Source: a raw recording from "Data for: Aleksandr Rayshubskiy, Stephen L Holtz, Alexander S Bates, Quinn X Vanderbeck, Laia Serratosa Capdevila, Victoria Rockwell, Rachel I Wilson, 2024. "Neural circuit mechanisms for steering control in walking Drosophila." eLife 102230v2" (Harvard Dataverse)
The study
The paper concerns neural circuits for steering in walking Drosophila. This deposit holds 177 two-photon volumetric trials of the central complex, from four experimental and four control flies. File labels suggest GCaMP6f in E-PG compass neurons and the ATP-gated channel P2X2 in P-EN1 neurons, with controls lacking the P-EN1 driver.

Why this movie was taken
It is one routine trial (experimental fly 22, trial 18) of a set apparently made to test the effect of puffs meant to activate P-EN1 neurons; it was not chosen for what it shows. Genotype, tethering on a ball and puffs are inferred. Top: green, channel 1 (inferred GCaMP6f, brighter when calcium rises); magenta, red detector, source unknown. Bottom: green dF/F of the same field, black-red-yellow-white for 0 to 1.1, relative to each pixel's 20th percentile. There are 250 frames, 0.2421 s each (60.5 s). Inferred puffs: 6.1, 22.3, 29.9, 37.4, 55.4 s; substance (presumably ATP), dose and site unrecorded. Each frame averages 3 volumes of 16 planes, so depths overlap. Data are smoothed, without motion correction, so brain movement can change dF/F. The neuropil is not named; orientation and scale are unknown; walking is not shown.

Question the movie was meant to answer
Does the green signal change in level or position over the trial, and does any change relate to the puff times?

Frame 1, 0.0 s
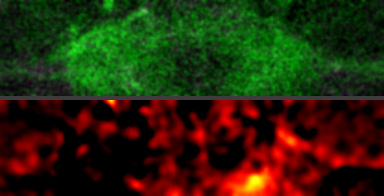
The arched neuropil, with its dim centre, is probably part of the central complex where E-PG compass neurons carry the fly's heading signal; a ring-shaped ellipsoid body cut by the field edge or a bridge-like arch are both possible. In other work, E-PG neurons tile the ellipsoid body in wedges and project to the protocerebral bridge. Local excitation and broad inhibition confine their activity to one "bump", which maps to one ring sector and appears as a repeated pattern across the two halves of the bridge. P-EN1 neurons carry turning signals and return E-PG input with an angular offset, pushing the bump around as the fly rotates. Here, P-EN1 neurons presumably express P2X2, so puffed ATP should depolarise them and may displace the bump.

Before the first inferred puff at 6.1 s, the E-PG population is already unevenly active. Calcium is raised most in the lower part of one limb, at the cropped edge, with a weaker patch on that limb's outer flank. The opposite limb has comparable resting GCaMP fluorescence but mostly near-baseline dF/F, so expression alone does not explain the asymmetry. This fits a spontaneous heading bump, though noise or brain movement could contribute, and one frame cannot show whether it persists or travels.

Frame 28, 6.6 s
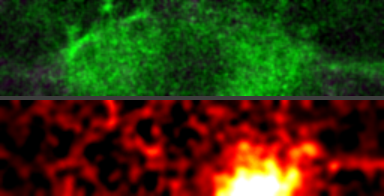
The E-PG population has switched from quiet to strongly active in one limb, about half a second after the first inferred puff. The same limb had been moderately active until 4.1 s, brightest near 3.6 s, then flickered down and was silent by 5.1–5.3 s. So the early patch was not a stable bump: it weakened, or moved past the cropped edge. Calcium creeps back weakly from 5.6 s, before the puff, then surges by 6.3 s and saturates dF/F at the cropped edge by 6.6 s, with raw GCaMP6f visibly brighter. The lower limb averages about 1.4 dF/F, roughly twice its earlier maximum. The opposite limb stays near baseline and its fine processes hardly shift, arguing against brain movement as the main cause.

One explanation is that ATP opened P2X2 channels in P-EN1 neurons, which then excited E-PG cells in this sector, with shared inhibition keeping the rest quiet; activating P-EN neurons reliably raises E-PG calcium in isolated brains (PMC5440168). GCaMP6f is fast enough to report this. The steep part of the rise falls within about one frame of the puff, but its slow foot came earlier, so a spontaneous bump re-entering view as the fly turned could have begun it. One puff cannot settle that.

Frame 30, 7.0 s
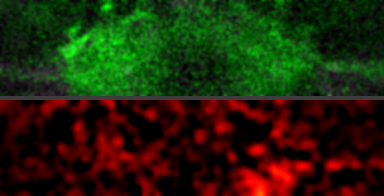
The E-PG activity in the active limb collapses almost as quickly as it appeared. dF/F is saturated at 6.6 s, patchy by 6.8 s, and only a weak remnant is left near the cropped edge at 7.0 s, with raw GCaMP6f dimming alongside it. The signal roughly halves with each frame, and GCaMP6f itself takes a few tenths of a second to decay, so the E-PG cells here probably lost their excitatory drive abruptly rather than winding down gradually.

If P2X2-driven P-EN1 input caused the rise, it was brief, or it pushed the bump onward and inhibition silenced the sector left behind. No comparable dF/F peak appears in the opposite limb or across the arch, so a displaced bump would have to lie outside the field; a general drop in activity or a natural turn also remains possible. The opposite limb's processes shift only slightly and its GCaMP6f level stays within a few percent, so sideways brain movement contributes little to the loss.

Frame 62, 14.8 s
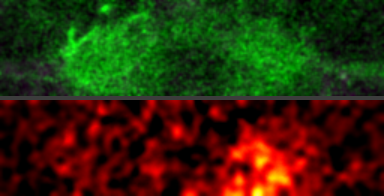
The E-PG cells in the active limb switch on and off repeatedly without a new puff. Calcium recovers moderately by 7.7–8.3 s, is near or below baseline from 9.7 to 11.1 s, rises moderately along the cropped edge from 12.1 to 12.9 s, is gone at 13.6 s, and returns by 14.3 s, reaching further up the limb at 14.6–14.8 s. Raw GCaMP6f follows, filling the limb when active and leaving a thin, dim band when quiet.

No inferred puff falls between 6.1 and 22.3 s, so these episodes are ongoing dynamics, or conceivably lingering ATP. Each averages only about 0.5–0.7 dF/F across the lower limb, less than half the 6.6 s peak, so that burst remains distinctive in size. A heading bump swinging in and out of view as the fly turns back and forth fits. In the bridge, E-PG activity forms two bumps, one on each side (PMC5440168); fluctuation in one limb alone therefore fits a ring-shaped ellipsoid body, cut by the field edge, better. The opposite limb's GCaMP6f stays steady throughout, so movement of the whole structure is a weak explanation, although a tilt affecting this limb alone cannot be excluded.

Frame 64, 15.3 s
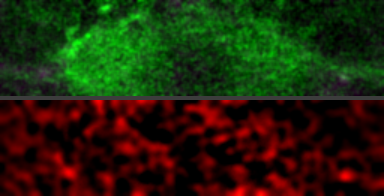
The E-PG cells in the active limb fall silent again within about half a second, with no puff near. Calcium fades first in the upper part of the limb, lingers at 15.1 s as a moderate patch along the cropped edge, and is near baseline by 15.3 s, while raw GCaMP6f dims and spreads more thinly. That speed is close to GCaMP6f's own decay, so spiking probably dropped sharply.

The 7.0 s collapse had the same tempo and also ended at the cropped edge, so it needs no puff-specific cause. The retreat toward that edge fits a heading bump rotating out of view, but a sector fading where its peak was strongest would look similar. No matching dF/F rise appears in the opposite limb or across the arch.

The opposite limb's forked process blunts slightly as the active limb dims, but that limb keeps its brightness, so a change in imaging depth shared by both limbs is unlikely to explain the loss.

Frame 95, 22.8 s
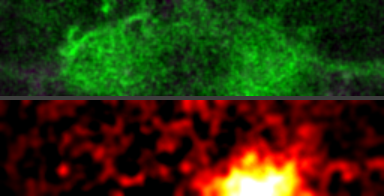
The E-PG cells in the active limb fire strongly again, about half a second after the second inferred puff at 22.3 s, much as they did after the first. They were not silent beforehand: a moderate flare returned at 15.6–15.8 s, calcium was near baseline at 16.5 s, formed a thin patch confined to the cropped edge from 17.5 to 19.2 s, spread moderately up the limb by 20.4 s and was moderate at the edge at 21.6–22.4 s. It then doubles by 22.6 s, and by 22.8 s dF/F saturates at the lower limb and raw GCaMP6f brightens, while the opposite limb stays low.

This repeat strengthens the case for a puff effect, because the surge starts within about one frame of the stated puff and reaches about 1.3 dF/F, nearly twice any unprompted episode so far. P2X2-driven P-EN1 input may have boosted E-PG cells already active here, or drawn a bump lying just outside the field into view. Each P-EN neuron feeds one tile-shaped sector of the ellipsoid body (PMC5440168), so ATP reaching the same few P-EN1 cells each time would excite the same place, as seen. A puff-startled turn could still produce a rise. The opposite limb's processes shift only slightly, so a movement artefact is unlikely to account for it.

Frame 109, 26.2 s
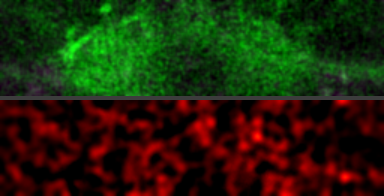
The E-PG cells in the active limb lose their post-puff activity within about 1.3 s, then fire a second, weaker burst with no puff. Calcium shrinks to the cropped edge by 23.3 s and is near baseline at 24.1–24.3 s. By 24.5 s it rises again, this time mid-limb with the edge itself less dominant, strengthens and reaches the edge by 25.0 s, flickers down at 25.5 s, partly recovers by 25.8 s and is gone at 26.2 s.

The upper part of the limb is more active in this second burst than in the puff response, so the two peak in different places. Bump entry across the cropped edge, which I favoured earlier, cannot explain every episode. A bump may instead arrive from sectors overlapping in depth, or activity may flare locally.

Delayed network rebound or lingering ATP could drive the second burst, but similar recoveries occurred far from puffs. It averages about 0.7 dF/F, little more than half the puff response, so the two stand apart in size as well as position. The opposite limb stays low, without a matching peak.

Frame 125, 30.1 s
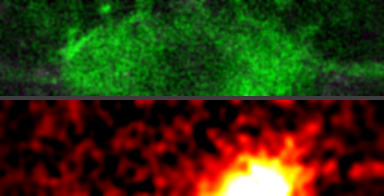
The E-PG cells in the active limb leap from weak activity to saturation within about one frame of the third inferred puff at 29.9 s. A weaker, unprompted run came first: calcium rose through the limb by 26.5 s, dipped at 27.2 s, concentrated at the cropped edge by 28.2 s, and lingered weakly from 29.2 to 29.9 s. At 30.1 s dF/F saturates and raw GCaMP6f brightens across the lower limb, while the opposite limb stays low.

All three puffs so far have been followed by saturating activity here, and no unprompted episode has reached that level, which strengthens the case for brief P2X2-driven P-EN1 input, probably boosting E-PG cells directly or pulling a bump into this sector. All three puff responses peak low in the limb with a similar profile, whereas unprompted episodes vary between the edge and mid-limb, as expected if the puff excites a fixed set of P-EN1 cells. The rise is fast but feasible for local ATP, and the frame at 29.9 s shows no earlier onset; a puff-startled turn remains possible. The band extending outward from this limb also brightens, probably through active E-PG neurites.

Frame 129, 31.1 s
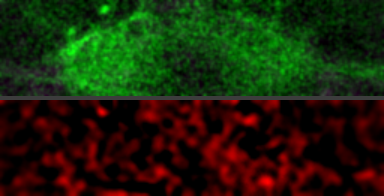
The E-PG cells in the active limb complete a brief burst and shut off. Calcium is still rising at 30.1 s, covers the most tissue at 30.4 s, when the lower limb averages nearly 2 dF/F, remains saturated at 30.6 s, is down to a moderate strip by 30.9 s and is near baseline at 31.1 s, with raw GCaMP6f dimming in step. Activity therefore peaks about 0.5 s after the puff, a delay similar to the first two and plausible for locally applied ATP.

The fall from saturation within about half a second is near GCaMP6f's own decay, so drive probably stopped abruptly, as after the first puff. Activity retreats toward the cropped edge and outer flank, where a small spot, possibly a neurite, and the lateral band had also brightened. That could be slight bump displacement or uneven decay. The opposite limb shows no matching rise, so any relocated bump lies out of view, or inhibition or lost input simply silenced this sector.

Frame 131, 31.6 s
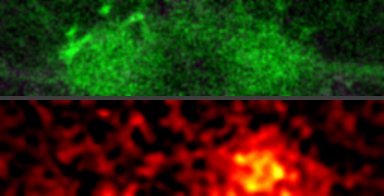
The E-PG cells in the active limb fire again after only about half a second of silence, with no new puff. Calcium is near baseline at 31.1 and 31.3 s, then jumps by 31.6 s to a moderate to strong patch in the lower to middle limb, about a third as strong on average as the burst just ended. Raw GCaMP6f gathers into a brighter, rounder mass there. A rise within about one frame suggests synchronous recruitment or a fast bump jump, since no activity is seen travelling in from a neighbouring region. The patch sits further from the cropped edge than the puff response did, so a different set of E-PG cells probably contributes.

A second burst now follows each of the three puffs by roughly 2 s (by 7.7, 24.5 and 31.6 s). Network rebound after P-EN1 drive, or a bump returning once that drive ends, could produce this. However, unprompted episodes recur every few seconds too, so the match may be chance. The opposite limb's fine processes sharpen a little, but its GCaMP6f level does not change, so linked brain movement probably adds little.

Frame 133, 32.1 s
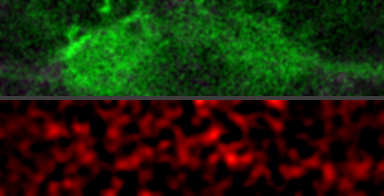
The E-PG cells in the active limb, or the part of them in view, go from moderate to strong signal to baseline in about one frame, ending an episode of roughly half a second with no new puff. Calcium stays high at 31.8 s, with the patch broadening toward the cropped edge and its brightest spots easing slightly, then is lost across the whole limb by 32.1 s, leaving no remnant at the edge.

GCaMP6f usually takes longer than this to clear in other neurons, so silenced spiking alone is a strained explanation. Yet movement does not readily replace it: the opposite limb's processes shift only slightly, its GCaMP6f level is unchanged, and so small a sideways shift would alter the active limb's brightness by only a few percent. The thinner band the limb leaves behind is its usual quiet appearance. A tilt that carries just this limb out of the imaged depth remains possible. The speed is best left unexplained, and whether this burst is rebound or an ordinary unprompted episode stays open.

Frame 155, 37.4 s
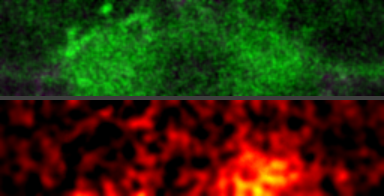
The E-PG cells in the active limb are already firing moderately as the fourth inferred puff arrives at 37.4 s, so this level cannot safely be credited to it. Calcium rises at the cropped edge by 32.6–33.0 s, is near baseline at 33.8 s, fills the lower and middle limb by 34.7 s, concentrates at the edge with a weaker tail toward the dim centre by 35.7 s, is more diffuse at 36.4 s, flares moderately to strongly through the limb at 36.7 s, eases, and strengthens again by 37.4 s.

That shifting peak fits a heading bump drifting among neighbouring sectors, with the edge and dim-centre signal possibly belonging to a part of the ring cut off by the field, though uneven local firing would look similar. The opposite limb's bright process looks much alike at 33.8 and 34.7 s while the active limb brightens, so movement explains this rise poorly.

These further unprompted episodes weaken my suggestion of a distinctive rebound about 2 s after each puff. Faint spots at the opposite limb's cropped edge are too weak to count as a second peak.

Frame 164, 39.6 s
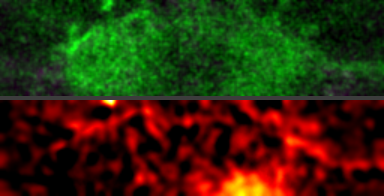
The E-PG cells in the active limb jump from moderate firing to nearly the strength of the third response within about half a second of the fourth inferred puff. dF/F already saturates by 37.7 s and peaks at 37.9 s, when the lower limb averages about 1.7 and raw GCaMP6f brightens too, along with a spot on the outer flank and weaker signal in the lateral band. All four puffs have now been followed by saturation here, and nothing else has saturated. The steep rise falls within about one frame of the stated puff time, which favours P2X2-driven P-EN1 input adding to existing activity, although calcium was already fluctuating at a moderate level beforehand.

The decline is slower than after earlier puffs: the saturated area shrinks to the cropped edge by 38.1 s, signal is moderate by 38.9 s, and it then holds a plateau to 39.6 s close to its pre-puff level rather than falling silent. GCaMP6f decay alone should be faster, so drive probably tapered onto whatever was sustaining this sector, or a bump drifted partly out of view. There is no rebound burst so far.

The opposite limb shows no matching peak; the bright spot above it follows a shifting process, so it is probably movement.

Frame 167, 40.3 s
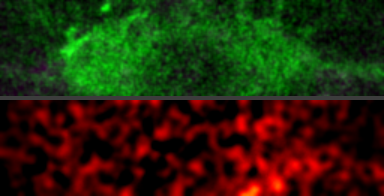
The E-PG signal in the active limb flickers rather than building into a sustained burst. Calcium drops from a moderate edge patch at 39.6 s to a weak strip at 39.8 s, returns to a moderate to strong patch across the lower limb at 40.1 s, then falls back to weak edge spots by 40.3 s. At 40.1 s it averages about 0.7 dF/F, under half the fourth puff response and within the range of unprompted episodes. Raw GCaMP6f fills the lower limb at 40.1 s and thins again afterward.

A rise can happen this fast, but losing most of such a signal in one frame is quicker than GCaMP6f usually clears. The opposite limb's process does shift between 39.6 and 40.1 s, yet it is nearly still at 40.1 and 40.3 s and keeps its brightness, and a shift of that size would change this limb's signal only slightly. Real changes in firing are therefore the likelier source, with a local tilt in depth possible.

The 40.1 s peak comes 2.7 s after the fourth puff, but one frame is weak evidence for rebound. The opposite limb shows no matching peak.

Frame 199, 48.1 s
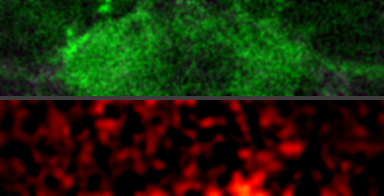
The E-PG cells in the active limb fall silent, flare once more, then enter the longest quiet spell so far, with only a weak return at its end and no new puff. Calcium is below baseline at 40.6–40.8 s, returns by 41.1 s and stays moderate, mainly at the cropped edge with spread into mid-limb, until 42.5 s. It is lost within one frame, and from 43.0 to 47.1 s the limb stays at or near baseline apart from brief, weak edge flickers at 43.2 and 43.7 s. From 47.4 to 48.1 s a weak to moderate patch reappears at the edge, nearer the dim centre.

In other flies, E-PG bump amplitude grows with turning speed (PMC5440168). A bump parked out of view, or a weak bump in an inactive fly, would both fit this lull. The opposite limb shows no matching rise. The saturated spot above it at 43.0 s sits on a shifting process, so it is probably movement; the active limb's silence outlasts it by several seconds, so movement does not explain the lull.

That return, over 9 s after the fourth puff, again shows that this sector reactivates weakly unprompted.

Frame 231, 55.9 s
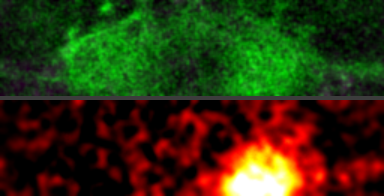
The E-PG cells in the active limb leap from a quiet state to saturating activity about half a second after the fifth inferred puff at 55.4 s. The 48.1 s patch came to nothing: calcium is near baseline from 48.4 to 50.1 s. A weak episode then builds at the cropped edge from 50.3 s, reaches mid-limb at 51.8 s and is gone by 52.2 s. The limb is silent until 54.7 s and shows only faint signal at 55.2–55.4 s. Calcium climbs by 55.6 s, and by 55.9 s dF/F saturates and raw GCaMP6f brightens across the lower limb.

All five puffs have now been followed by saturation here, no other moment in the trial so far reaches it, and this one broke a lull, so chance overlap with spontaneous bursts is unlikely. P2X2-driven P-EN1 input probably recruited silent E-PG cells or drew a bump in from out of view. The opposite limb shifts slightly but keeps low dF/F, so movement is a weaker explanation. The strong rise begins within about one frame of the puff; a puff-startled turn would need controls to exclude.

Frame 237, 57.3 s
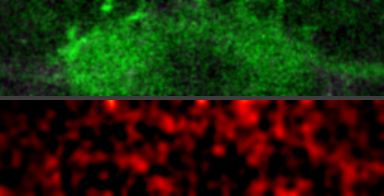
The E-PG cells in the active limb peak just after the last frame described, then fall silent over about 1.2 s. Saturated dF/F is widest at 56.1 s, some 0.7 s after the fifth puff, when the lower limb averages about 1.7, and shrinks at 56.4 s. By 56.9 s the remaining signal is patchy and moderate, extending into mid-limb; by 57.1 s it is still moderate at the edge and weaker above, and one frame later, at 57.3 s, it is near baseline. Raw GCaMP6f dims in step.

This stepwise fall resembles the declines after the second and fourth puffs more than the abrupt ends after the first and third. A pulse of P2X2-driven P-EN1 input that tapers as ATP clears could produce it, stretched by GCaMP6f's own decay. The puff-linked response therefore seems transient but variable in length.

The active area mostly fades in place, without a clear peak appearing in the opposite limb or across the arch, so these frames do not show a displaced bump. The opposite limb's processes shift only slightly, making movement an unlikely main cause, though a tilt of this limb could contribute to the final drop.

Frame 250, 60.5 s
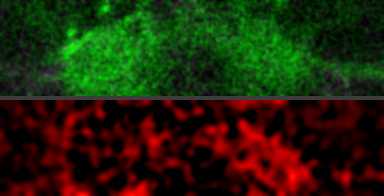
The E-PG cells in the active limb stay mostly quiet after the fifth puff response, with only weak, diffuse calcium that never nears saturation. A brief edge flicker at 57.8 s and a faint mid-limb patch at 58.3 s have thinned by 58.8–59.0 s. Low signal then spreads along the limb from 59.5 to 60.5 s, with raw GCaMP6f changing little. The persistence over those last frames hints at slight recruitment or a weak bump edging back, but the level is close to the background flicker.

No second burst appears up to 5.1 s after the puff. This further weakens the idea of a rebound about 2 s after each puff. The opposite limb's edge spots at 58.8 and 60.5 s are also weak, so no displaced bump is evident.

Over the trial, E-PG calcium in one limb rises and falls repeatedly, but saturating activity follows all five puffs and occurs at no other time: puff peaks average about 1.3–1.9 dF/F across the lower limb, against at most about 0.7 for unprompted episodes. That strongly links the large bursts to the puffs and supports brief P2X2-driven excitation. Whether it acts through P-EN1 rather than a startled turn still rests on the control flies.

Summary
E-PG neurons are known to hold heading as a bump of activity, confined by broad inhibition and moved by P-EN1 neurons as the fly turns. Here, GCaMP6f in one limb of the arched neuropil, probably a cropped ellipsoid body, switched between near silence and moderate signal every few seconds. Moderate activity from 0.0 to 4.1 s faded by 5.1 s. Each inferred puff was then followed by a saturating burst, clear within about one frame and peaking 0.5–0.7 s later (6.6, 22.8, 30.4, 37.9 and 56.1 s). These bursts averaged about 1.3–1.9 dF/F across the lower limb and faded within one to two seconds. Episodes without a new puff, including 3.6, 14.6, 25.0, 31.6 and 40.1 s, never exceeded about 0.7. Activity was low from 43.0 to 55.4 s, apart from weak patches near 48 and 51–52 s, and stayed weak from 57.3 to 60.5 s. The opposite limb stayed flat throughout. Puff-driven P-EN1 excitation best explains the large bursts; spontaneous bump movement probably explains most of the smaller ones.

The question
Yes for level; only modestly for position. The active limb swings from silence (5.3 s) to saturation (30.4 s). All five inferred puffs, and no other moment, are followed by saturation here, about twice the largest unprompted episode. The fifth is the most persuasive because it breaks a quiet spell; weak calcium was already returning before the first, and moderate activity preceded the second and fourth. Puff responses peak in the same low part of the limb, whereas unprompted activity shifts between the cropped edge (17.5–19.2 s) and mid-limb (24.5 s). No peak travels to the opposite limb. Small sideways shifts of the brain do not track the signal, so lateral movement is a poor explanation, though a local tilt in depth is not excluded. In three trials from two other experimental flies, each puff with enough recording after it was also followed by a strong rise in one fixed sector, and where a bump lay elsewhere it faded as that sector lit up. One driverless control trial with eight puffs showed no puff-locked rise, but its E-PG signal was weak. Inferred puff times and unseen walking still limit the causal claim.

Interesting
1. Only one limb fluctuates, although both have resting GCaMP6f. The bridge should show a bump on each side (PMC5440168), so a single active limb favours a ring. The bump may live mostly in the part cut off by the field, or steady activity in the other limb may be hidden by its baseline. The asymmetry is clear; its cause is not. Image the whole structure with ball tracking and a calcium-independent reference.

2. Unprompted episodes shift along the limb, and the 24.5 s burst begins mid-limb. This could be a bump following turns, or local bursting. I am confident of the recurrence, and fairly confident it is neural because the opposite limb's brightness holds, but some losses (32.1, 42.8 s) look too fast for GCaMP6f alone. Separate depths, correct motion and compare with turning.

3. Puff-linked responses vary: those after puffs one and three end abruptly, those after two, four and five more gradually, and the fourth falls back to its earlier moderate level. Network state may set their duration, but differing ATP delivery could too; confidence is low. Trigger repeated, dye-tracked puffs at defined bump positions, with vehicle and driverless controls.

